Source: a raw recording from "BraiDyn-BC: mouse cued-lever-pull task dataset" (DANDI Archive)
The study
25 mice were imaged over 15 sessions while water-restricted and head-fixed, learning to pull a lever with the right forelimb within 1 s of a tone and hold it for water. The collection was made to relate cortex-wide activity to movement and learning.

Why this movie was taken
One of many recordings, not chosen for what it shows. Awake male VGluT1-Cre::Ai162 mouse, 203 days old, training day 5 (16 of 281 trials rewarded). GCaMP6s in excitatory neurons reports population calcium, imaged through intact skull. Olfactory bulbs at top, visual cortex at bottom, left hemisphere on the left. Left panel: blue-excited fluorescence, fixed contrast. Right: blue minus violet dF/F against each pixel's 25th percentile, -9.7% (black) to +33.4% (white); some blood-flow signal may remain on vessels. 199 frames, 0 to 59.4 s, about 0.3 s apart, each averaging 9 raw frames, so faster events blur. Spatial scale not recorded. Tones (0.2 s): 3.8, 9.0, 13.5, 18.2, 23.2, 38.8, 43.4, 48.1, 52.9, 57.6 s (missed); 31.8 s (pull too short). No water or detected licks. Pulls: 5.0, 25.3-25.5, 28.1, 32.5, 35.1 s. Body movement (2 s means; session average 1) was highest at 0-2 and 26-28 s, also raised at 24-26, 28-30 and 32-34 s.

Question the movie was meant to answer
Does cortical activity change over the clip, where, and does any change coincide with tones, pulls or body movement?

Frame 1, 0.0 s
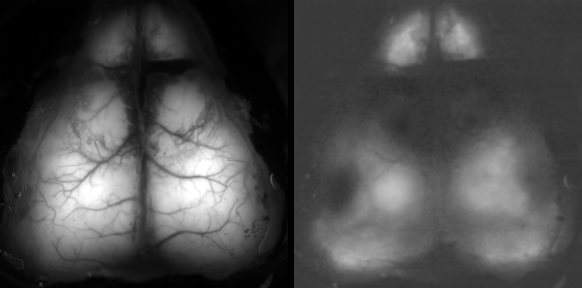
The excitatory neurons of both cerebral hemispheres and the olfactory bulbs are being filmed together in an awake mouse. When they fire, calcium enters and GCaMP6s brightens, so each pixel pools many cell bodies and processes, weighted toward the upper layers. Normally, sensory input and motor commands recruit frontal motor, somatosensory, parietal and visual areas through thalamic and corticocortical connections, often in both hemispheres, while arousal and movement shift activity broadly. GCaMP6s decays slowly, so brief bursts will outlast the firing. The recording can test whether tones, lever pulls or other movements engage this network in a mouse that still rarely earns water.

The cortex is already active, but unevenly. Calcium is well above each pixel's low reference in both olfactory bulbs, the medial parietal/posterior somatosensory region and the posterior, probably visual, cortex, while frontal motor cortex sits near its reference. The hemispheres differ: the left has a compact medial focus beside a quiet lateral patch, at about its reference level and perhaps in whisker somatosensory cortex, whereas the right is more broadly active. That patch could mean little firing there or imperfect blood-flow correction. No tone or pull has occurred yet, but body movement is high, so movement-related sensory feedback and arousal probably contribute; sniffing could drive the bulbs.

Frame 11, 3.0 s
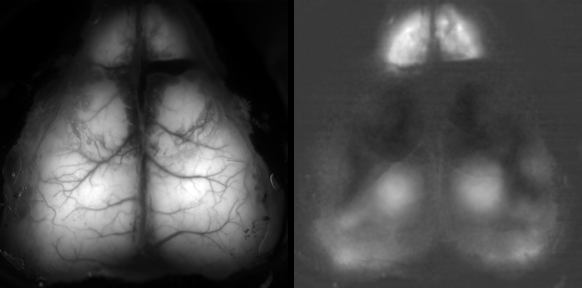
Excitatory populations in the medial parietal/posterior somatosensory cortex surge in both hemispheres and then quieten, all before the first tone or pull. Calcium there climbs to a peak at about 1.5-2.4 s and falls clearly by 3.0 s, while the broad right-sided activity contracts into a focus matching the left one. The rise overlaps the period of high body movement, so trunk or limb feedback and arousal probably drive it. Matched timing across the midline suggests shared input or callosal coupling.

Frontal motor cortex does not join in. Its corrected signal dips about 4-5% below reference on both sides by 0.6 s, but its fluorescence before blood-flow correction stays within about 3% of its own low reference until 1.8 s. It is therefore quiet rather than clearly suppressed, and the correction probably deepens the dip. The anterolateral cortex brightens briefly at 2.1-2.4 s, perhaps from orofacial sensorimotor activity. The olfactory bulbs brighten and stay high, so their drive outlasts the parietal surge. The low lateral patch also appears on the right, so it is not a fixed left-sided feature.

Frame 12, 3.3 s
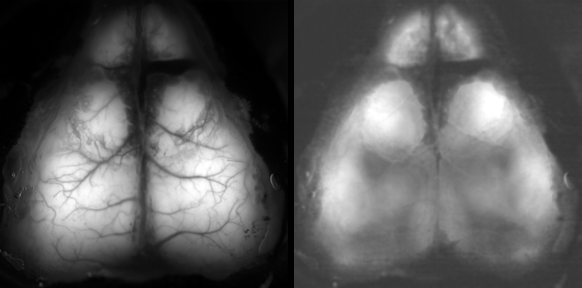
Excitatory neurons in frontal motor cortex switch abruptly from quiet to strongly active in both hemispheres, together with a lateral band that is probably whisker and orofacial somatosensory cortex. Within one 0.3 s step, frontal calcium climbs from below its reference to near the top of the scale, with the strongest activity in its anterolateral part. This is too fast for blood flow, so it probably reflects a synchronous burst. Retrosplenial cortex along the midline rises slightly, while the medial parietal foci and the olfactory bulbs fade.

The burst precedes the 3.8 s tone and the 5.0 s pull, so the tone did not evoke it. Body movement has also dropped from its early high, although its 2 s average could hide a brief twitch. Whisking or jaw movement, which would engage linked motor and sensory areas, is a plausible cause; a spontaneous, arousal-related burst is another. Vessels and sutures may sharpen the frontal borders.

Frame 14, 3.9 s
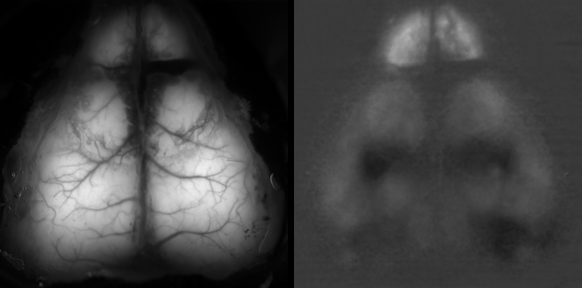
The excitatory network drops out of its brief bilateral burst almost as quickly as it entered it. Frontal motor calcium falls by about a third and lateral somatosensory calcium by about 40% by 3.6 s, and both are only slightly above reference by 3.9 s. Retrosplenial and medial parietal cortex fade with them, so a shared drive has probably ended. The limb or adjoining somatosensory cortex behind the frontal areas sinks below reference, and visual cortex, most clearly on the right, dips slightly below. This could be reduced firing or a blood-flow residue. The olfactory bulbs fade but stay bright, so their drive is at least partly separate.

The decline starts before the 3.8 s tone, so the tone did not trigger it. No tone response is visible yet, but this frame is too early to rule one out.

The last step, from about 19% to 5% in 0.3 s, is faster than GCaMP6s alone should allow: in this same mouse under anaesthesia, the frontal signal takes about 0.7 s to halve after a burst. A blood-flow or other optical contribution to the fall is therefore likely. The burst itself appears in the uncorrected fluorescence and the brain does not visibly shift, so sideways movement did not create it.

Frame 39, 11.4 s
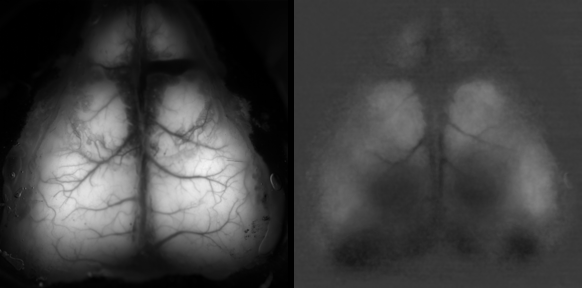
Excitatory neurons fall quiet across most of the cortex, then move between a frontal-lateral and a visual pattern on both sides, without following the task cleanly. By 4.8 s, 1 s after the missed tone, limb and lateral somatosensory cortex are at or near the bottom of the scale. Around the 5.0 s pull this reverses: visual cortex brightens by 5.1 s, then small medial parietal and limb foci emerge by 5.4-5.7 s, reaching about 7% and 3%. The recovery is equal in the two hemispheres, so it shows no left-sided response to this right-forelimb movement, though limb feedback could contribute.

By 6.3 s, most of the posterior and lateral cortex is below reference again. Frontal motor and lateral somatosensory cortex then surge together by 7.8 s, without a tone or pull, and visual cortex is already rising, so the two patterns overlap. Visual cortex peaks at 8.7-9.0 s, as the tone sounds. Most cortex quietens by 10.2 s, and the frontal-lateral pattern returns more weakly at 11.4 s. Its recurrence supports a real network state, perhaps linked to whisking or arousal.

The olfactory bulbs fade almost to reference on a slower course, supporting separate drive, possibly sniffing. Dark vessels at 10.2-11.4 s suggest residual blood-flow signal, so the low parietal and visual areas may not be purely reduced firing.

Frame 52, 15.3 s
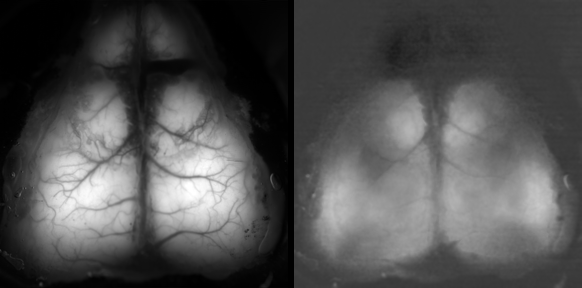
Excitatory neurons go through a run of bilateral frontal surges, the last ending with activity spreading across the posterior cortex. A weaker pulse at 12.3 s joins medial frontal and retrosplenial cortex. By 12.9 s, anterolateral frontal cortex jumps to about 20% above reference; by 13.2 s the lateral, probably whisker, somatosensory and lateral visual areas are also high, while the limb/parietal cortex between them stays low. The frontal-lateral and visual patterns again occur together.

This surge starts about 0.6 s before the 13.5 s tone and has largely left frontal cortex by 14.1 s. Frontal cortex rises again at 14.7 s, with its peak now more posteromedial. By 15.3 s that activity has shrunk to a medial focus, while parietal and retrosplenial cortex fill in on both sides and the olfactory bulbs, chiefly the left, dip slightly below reference. A delayed tone response is possible, but similar surges occur without tones. With no pull and no notable body movement, whisking or an arousal shift is more likely.

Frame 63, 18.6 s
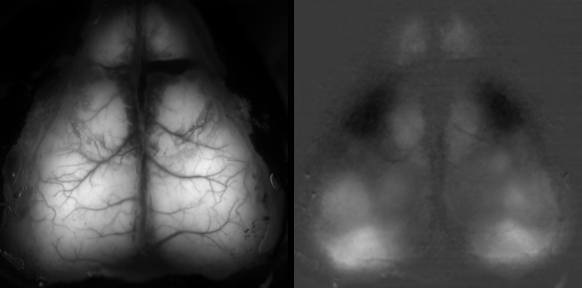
The excitatory network makes two frontal surges in quick succession and then hands over to visual cortex, in both hemispheres and before the 18.2 s tone. By 16.2 s, medial frontal, retrosplenial and parietal cortex rise together to about 18-23% above reference, and activity is fairly even by 16.5 s, with retrosplenial cortex slightly ahead. At 16.8 s, frontal motor and lateral, probably whisker, somatosensory cortex jump to near the top of the scale. This second surge has largely faded by 17.4 s, as visual cortex brightens, more strongly on the left. By 18.0-18.6 s, visual cortex leads on both sides and only a small medial frontal focus persists.

The tone therefore started neither phase. With no pull and no notable body movement, a whisking bout or arousal change, then a shift in visual or internal drive, is a plausible guess. The olfactory bulbs rise slightly above reference only from 18.3 s, perhaps from sniffing; a tone effect cannot be excluded.

Anterolateral cortex falls well below reference after the surge, which could be reduced firing or delayed blood-volume increase that is incompletely corrected.

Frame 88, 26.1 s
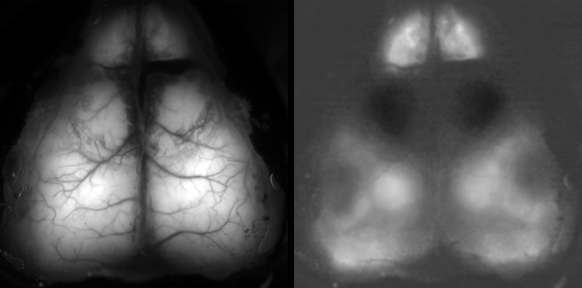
Excitatory neurons pass from a broad, quiet-period activation into a pattern that closely repeats the opening seconds, when body movement was also high. A brief anterolateral frontal pulse at 19.5 s ends with most of the cortex below reference at 20.1 s. Calcium then rises in pulses across posterior, lateral and medial frontal cortex from 20.4 to 22.5 s. The medial parietal areas peak within this broad rise, reaching about 20% on both sides at 21.3 s without a pull or notable body movement, while the olfactory bulbs sink below reference. This may be a low-arousal state with less sniffing, and it shows that strong parietal activity does not require body movement.

By 23.7 s, after the 23.2 s tone, most cortex has fallen and mainly visual cortex stays active; dark vessels suggest some of that fall is blood-flow residue. No broad tone-evoked rise is visible.

Limb and posterior cortex climb from about 24.9 s, before the 25.3-25.5 s pull, with the limb area higher on the right. By 26.1 s, with movement high, medial parietal/posterior somatosensory foci and both bulbs are bright and frontal motor cortex is slightly below reference. The foci brighten in raw fluorescence too. The compact foci and bright bulbs strengthen the link to body movement, probably through somatosensory feedback, arousal and sniffing. The early, bilateral rise argues against a response specific to the right forelimb.

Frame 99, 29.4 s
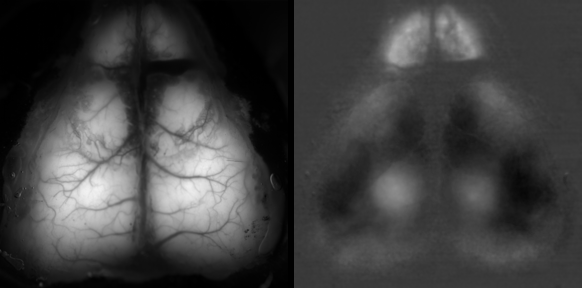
Excitatory neurons in the medial parietal/posterior somatosensory cortex build up activity in both hemispheres during the strongest body movement, then quieten abruptly. Calcium in both foci climbs from 26.7 s to a peak of about 32% around 28.2 s. At 28.8 s it is still near peak on the left but already falling on the right, and it is down by more than half on both sides by 29.4 s, with raw fluorescence dimming too. The rise precedes the 28.1 s pull and no tone sounds, so sustained trunk or limb feedback plus arousal is likelier than a pull command. The olfactory bulbs brighten in parallel, the left more, and outlast the foci, perhaps through sniffing.

Frontal motor and lateral, probably whisker, somatosensory cortex read further below reference until about 29 s. Their fluorescence before blood-flow correction stays close to its own low reference, however, so these areas are quiet and much of the apparent depth probably comes from the correction. As the foci collapse, anterolateral cortex rises on both sides while medial frontal cortex stays low, resembling the opening handover and perhaps reflecting orofacial activity. Midline veins brighten briefly at 27.3 s without a measurable shift of the brain, another sign of blood-flow residue.

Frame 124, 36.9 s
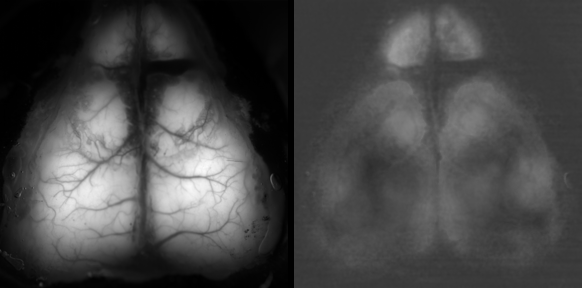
Excitatory neurons in the medial parietal/posterior somatosensory cortex surge again in both hemispheres, once more while the body is moving. The earlier foci fade by 30.6 s as anterolateral frontal cortex rises. The olfactory bulbs brighten first, from about 30.9 s, and faint foci are back by 31.8 s, as the tone sounds. The foci then strengthen quickly, roughly doubling by 32.1 s, before the 32.5 s pull, and reach 20-26% by 33.0-33.3 s, with arms reaching toward lateral somatosensory cortex. The surge therefore begins before the pull, alongside the tone or the preparation and movement that followed it.

After the 35.1 s pull, when body movement was not notably raised, the foci rise only to 6-9%. That contrast favours limb or trunk feedback and arousal over the pull itself, although the tone could have prompted the larger movement.

Visual cortex leads at 34.5 s, more on the right, then fades, and most of the dorsal cortex apart from retrosplenial and visual areas is below reference at 36.0-36.6 s. By 36.9 s, medial frontal, retrosplenial and lateral, probably whisker, cortex rise together while the bulbs remain moderately bright, perhaps a return to the quieter-body network state. The darker midline vein suggests some blood-flow contribution.

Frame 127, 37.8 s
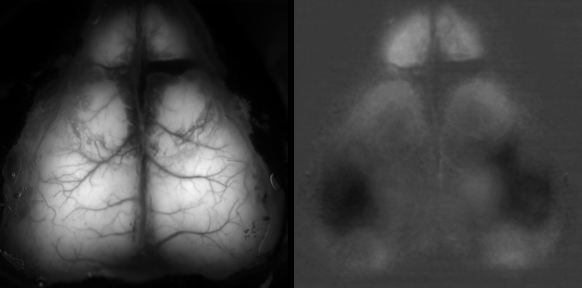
Excitatory neurons let the frontal-lateral rise go, and the lateral, probably whisker, somatosensory cortex ends below its reference on both sides. Retrosplenial calcium fades first, by 37.2 s, and the medial frontal foci shrink to a weak anterolateral rim. The lateral low appears on the left by 37.2 s, is clear on the right by 37.5 s and deepens in both by 37.8 s, to about 4-7% below reference. Visual cortex rises only a few percent, and by 37.8 s mainly on the right, so the handover is weak this time. A small right medial parietal focus persists.

With no pull and the next tone a second away, an internal shift, perhaps the end of whisking, is plausible. The lows are broad patches rather than vessel-shaped, and lateral fluorescence falls before blood-flow correction too, which favours reduced firing; the correction probably deepens them.

The olfactory bulbs hold steady, about 10-14% above reference, so they follow neither the lateral fall nor the frontal fade.

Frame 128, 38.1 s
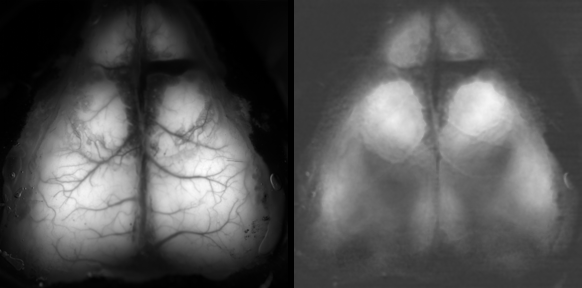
Excitatory neurons in frontal motor cortex and the lateral, probably whisker, somatosensory cortex fire up together again in both hemispheres, replacing the weak visual and parietal state within one 0.3 s step. Frontal calcium jumps from slightly above reference to near the top of the scale, and the lateral areas swing from below reference to about 20% above it. Retrosplenial cortex rises more modestly. Visual cortex slips back slightly, the right medial parietal focus is lost in a small general rise, and the olfactory bulbs do not change. The limb/parietal cortex between the active areas rises only a little and stays the lower region.

The surge precedes the 38.8 s tone by about 0.7 s and follows the last pull by 3 s, so neither explains it. A whisking or orofacial bout, or a spontaneous arousal-linked burst, is likelier. A brief interictal-like discharge is another possibility: in some other GCaMP6 mouse lines such events are bilateral, large and strongest in anterolateral cortex, without obvious behaviour (PMC5604087), but this movie cannot test for one.

Fluorescence before blood-flow correction jumps just as far and the brain does not shift, so sideways movement is not the source. The reversal is also too fast for blood volume alone.

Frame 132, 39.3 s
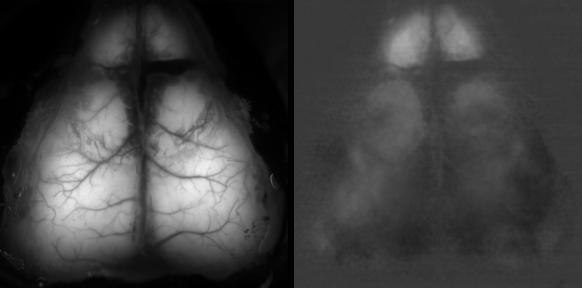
The excitatory network spreads its frontal-lateral burst into the cortex between, then falls quiet across both hemispheres. By 38.4 s frontal motor and lateral somatosensory calcium is already falling, while the low limb/parietal cortex fills in, so activity is perhaps passing inward through corticocortical connections rather than ending everywhere at once. By 38.7 s the contrast is much smaller, with medial frontal cortex still leading and lateral cortex fading. At 39.0 s only small foci in anterior somatosensory cortex and patches in the visual areas, stronger on the right, stand out, and they are largely gone by 39.3 s. Raw fluorescence dims too.

The decline begins before the 38.8 s tone, and no cortical rise follows it within 0.5 s. The visual phase is again weak and brief, so it is not a fixed sequel to the surge.

The olfactory bulbs rise a little from 38.4 s, as frontal calcium starts to fall, and hold that level to 39.0 s, again showing separate drive. Because the rise starts before the tone, the tone did not prompt it. The posterior and right lateral lows could be reduced firing or blood-flow residue.

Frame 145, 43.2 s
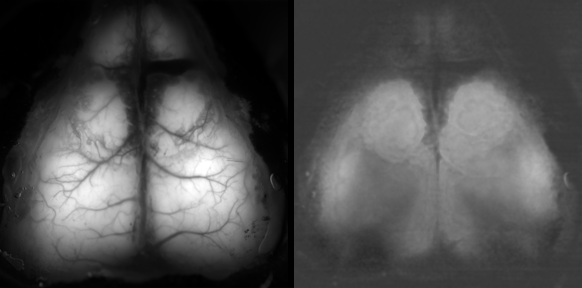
Excitatory neurons re-enter the frontal-lateral state, and frontal cortex holds it for over 3 s while lateral and retrosplenial cortex join in pulses. From the quiet of 39.3 s, frontal motor and lateral, probably whisker, somatosensory calcium rises by 39.6-39.9 s on both sides while lateral visual cortex drops below reference. Lateral calcium falls back by 40.2 s and rebuilds to about 17% at 41.7 s. Retrosplenial cortex peaks first at 41.1 s, has dimmed by 42.0 s and returns a little less strongly at 42.3-42.6 s, when visual cortex is low. By 43.2 s activity fills much of the limb/parietal gap, more on the right, and visual cortex recovers.

The rise starts about 0.8 s after the missed 38.8 s tone, so a delayed response is possible, but there is no pull or notable movement, and the final spread precedes the 43.4 s tone. The olfactory bulbs fade to reference, as at 21-22 s, so an internally driven, quiet-body state with less sniffing is plausible. In awake rats used to the scanner, resting signals in anterior cingulate and retrosplenial cortex fluctuate together (PMC3220684). The lows reverse within 0.6 s, which favours changed firing over blood volume alone, although bright vessel outlines show imperfect correction.

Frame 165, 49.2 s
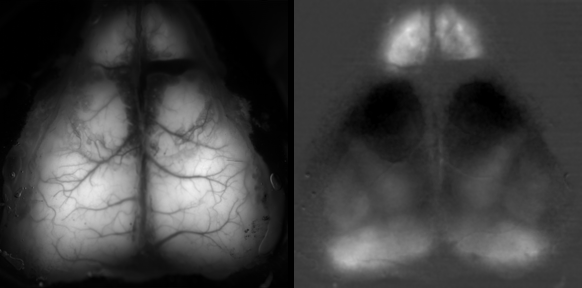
The excitatory network sharpens its long frontal-lateral state into paired foci, lets it fade, then flips to a pattern led by the olfactory bulbs and visual cortex. After a brief, mainly left visual rise at 44.1 s, calcium concentrates by 45.0-45.3 s in lateral, probably whisker, somatosensory cortex and a medial frontal spot on both sides, and is high again at 46.2 s. These may be linked whisker areas: in other mice, axons from whisker somatosensory cortex end in a frontal zone near the midline whose stimulation evokes whisking (PMC5196025). There is no pull or notable body movement then. Both fade by 47.1 s, recover partly at 47.4 s and are near reference by 48.3 s.

Visual cortex begins to rise at about 48.0-48.3 s, around the missed 48.1 s tone, and the bulbs, somatosensory and medial parietal cortex follow by 48.6-48.9 s, the parietal areas reaching about 11%. By 49.2 s the bulbs and visual cortex lead, while frontal motor cortex is about 7-9% below reference, equally so in raw fluorescence, which favours reduced firing. Body movement averages 1.3 over 48-50 s, its highest since the 32-34 s bout, so a modest movement, with or without tone-prompted alerting and sniffing, could account for this weaker version of the movement pattern.

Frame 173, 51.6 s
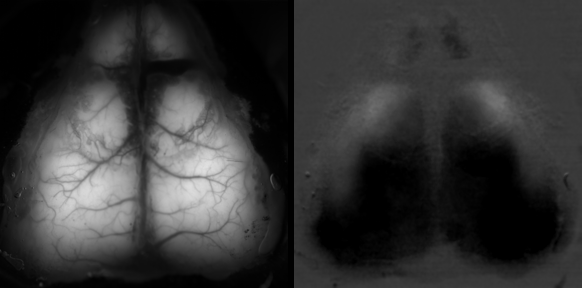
The excitatory network switches again from its olfactory bulb and visual pattern, and by 51.6 s activity is confined mainly to anterolateral frontal cortex on both sides. Until 50.1 s the bulbs and visual cortex stay active while frontal cortex is low, the medial parietal foci recover to about 7%, and lateral, probably whisker, somatosensory cortex sinks. This resembles a weaker form of the moving-body pattern, and body movement over 48-50 s is modestly raised. By 50.4 s frontal calcium recovers abruptly with small anterolateral foci, as parietal and visual activity falls. The bulbs fade later, between 50.7 and 51.6 s, which supports their separate drive.

Limb/parietal and visual cortex then fall to the bottom of the scale, while an anterolateral rim brightens, perhaps with orofacial activity. The switch comes over 2 s after the missed 48.1 s tone, without a pull, and as body movement returns below its session average, so the end of a small movement or a waning of alerting is plausible. Posterior fluorescence falls about 5-8% below its reference even before blood-flow correction, so the low probably reflects reduced firing mainly, with the correction deepening it.

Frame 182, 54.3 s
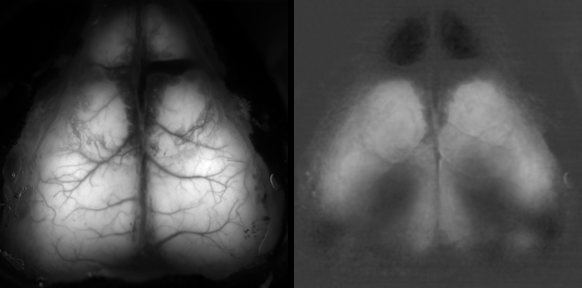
The excitatory network runs through two frontal surges separated by a short visual phase, and retrosplenial cortex joins only the second. Frontal motor and lateral, probably whisker, somatosensory calcium climbs on both sides by 52.2 s, then fades by 52.5 s as compact visual foci appear. Those foci brighten at 52.8 s while limb/parietal cortex sinks well below reference. All of this precedes the missed 52.9 s tone.

Frontal cortex is rising again by 53.1-53.4 s and stronger by 54.0 s, when visual cortex is low, but lateral cortex joins firmly only at 54.3 s. Retrosplenial cortex brightens abruptly in that same step, perhaps recruited through its connections with medial frontal cortex. As after the 38.8 s tone, a delayed tone response is possible, but the earlier surge needed no tone. With no pull or notable movement and the bulbs falling below reference, an internal, quiet-body state remains plausible.

The limb and parietal part of the deep posterior low at 51.6 s largely lifts within 0.6 s, while visual cortex needs about 0.9 s. Recovery this quick favours changed firing over slow blood volume.

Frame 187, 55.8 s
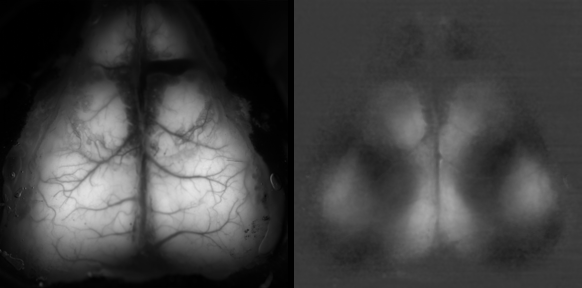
Excitatory neurons concentrate their activity in lateral, probably whisker, somatosensory cortex, then shift it toward a midline network of retrosplenial and medial frontal cortex. As the broad frontal surge weakens, paired lateral foci sharpen by 54.6 s and peak around 54.9 s, resembling those at 45.3 s, while retrosplenial calcium fades almost into its surroundings. It returns from 55.2 s and is strongest at 55.5 s, as the lateral foci decline and frontal activity contracts medially.

By 55.8 s the retrosplenial and medial frontal areas still stand out, but the limb and anterior somatosensory cortex between them and the lateral foci sinks below reference on both sides. This opposed timing supports a partly separate midline circuit, probably linked by direct corticocortical connections, rather than retrosplenial cortex simply joining the lateral surge.

No pull or notable movement occurs, and the next tone is nearly 2 s away. A whisking bout followed by an internal, resting-type state is plausible. The olfactory bulbs move back toward reference, so they do not share either pulse.

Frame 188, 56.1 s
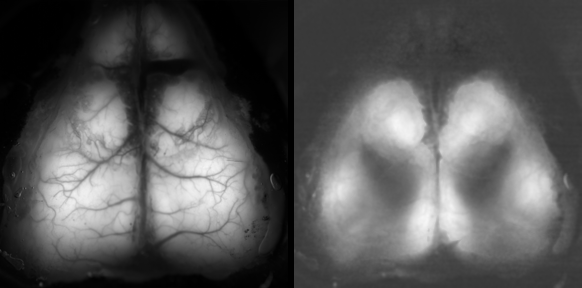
Excitatory neurons in the midline and lateral networks now fire up together, so the separation at 55.8 s lasts only briefly. Within one 0.3 s step, calcium nears the top of the scale in medial frontal motor and retrosplenial cortex on both sides and rises strongly in the lateral, probably whisker, somatosensory foci. Activity also fills the rest of frontal cortex. Visual cortex rises modestly, and limb/parietal cortex climbs from below reference to about its reference level while remaining the least active area between them. The olfactory bulbs stay near reference.

This weakens my case for a partly separate midline circuit: the areas can dissociate, but a shared drive, perhaps thalamic or neuromodulatory, may recruit them together. The surge precedes the 57.6 s tone by 1.5 s, without a pull or notable body movement, so a whisking bout or spontaneous arousal shift is plausible. Fluorescence before blood-flow correction rises too and the brain does not shift, so the regional pattern is best read as neural; the small brightening outside cortex is probably scattered light.

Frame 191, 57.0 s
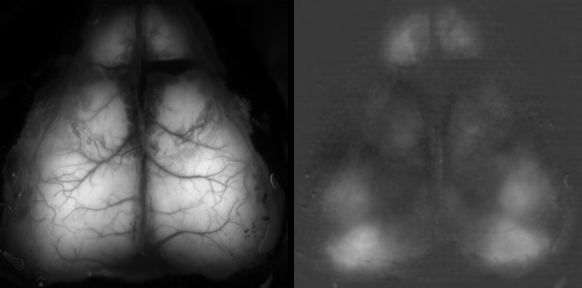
The excitatory network hands activity from its joint midline-lateral surge to visual cortex and the olfactory bulbs, before the 57.6 s tone and without a pull. Frontal motor and retrosplenial calcium drops by nearly half by 56.4 s and is close to reference by 57.0 s. The lateral, probably whisker, somatosensory foci slightly outlast them, so the shared drive ends unevenly. Visual cortex brightens more on the left from 56.4 s, as it did near 17.4 s, and leads on both sides by 57.0 s. A shift in visual input or internal state after a whisking bout is plausible. The frontal and retrosplenial fall is fast for GCaMP6s; the brain does not shift, so a blood-flow residue is a likelier contributor than movement.

The bulbs climb steadily alongside visual cortex, perhaps because sniffing resumes. Limb/parietal cortex stays low and the medial parietal foci do not surge, consistent with no notable body movement.

Bulb and visual activity also rose together at 49.2 s, then with frontal cortex far below reference and slight body movement. Here the pair precedes its tone, so a tone is not needed to produce it.

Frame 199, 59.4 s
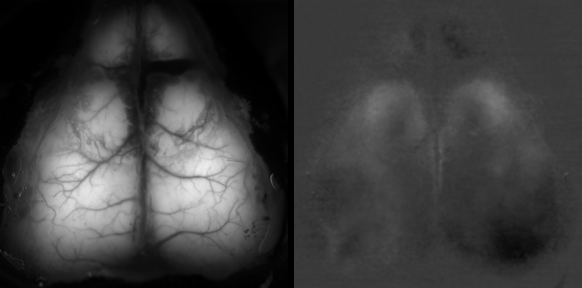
Excitatory neurons in the limb and adjoining parietal cortex rise moderately on both sides after the missed 57.6 s tone, then the network collapses. The low limb/parietal gap fills by 57.9 s, and by 58.5 s elongated foci reach about 10-14%, less than half the level seen during strong body movement and centred more anterolaterally, in the limb area. They brighten in raw fluorescence too, while anterolateral frontal cortex dips about 6% below reference. By 59.1 s the foci are nearly gone, and by 59.4 s an anterolateral frontal rim returns, repeating the earlier parietal-to-frontal handover.

Tone-prompted alerting or a brief postural movement is plausible; earlier tones lacked a consistent parietal response, although frontal calcium was usually lower after a tone than before it. There is no pull or notable body movement, but 2 s averages can hide a twitch.

The olfactory bulbs fade, the right first, rather than brightening with the foci. Left visual cortex outlasts the right, whose deep final low may combine reduced firing with blood-volume residue.

Across the clip, activity mostly alternates between bilateral network states, related more to body movement than to tones or pulls, but not fully explained by any of them.

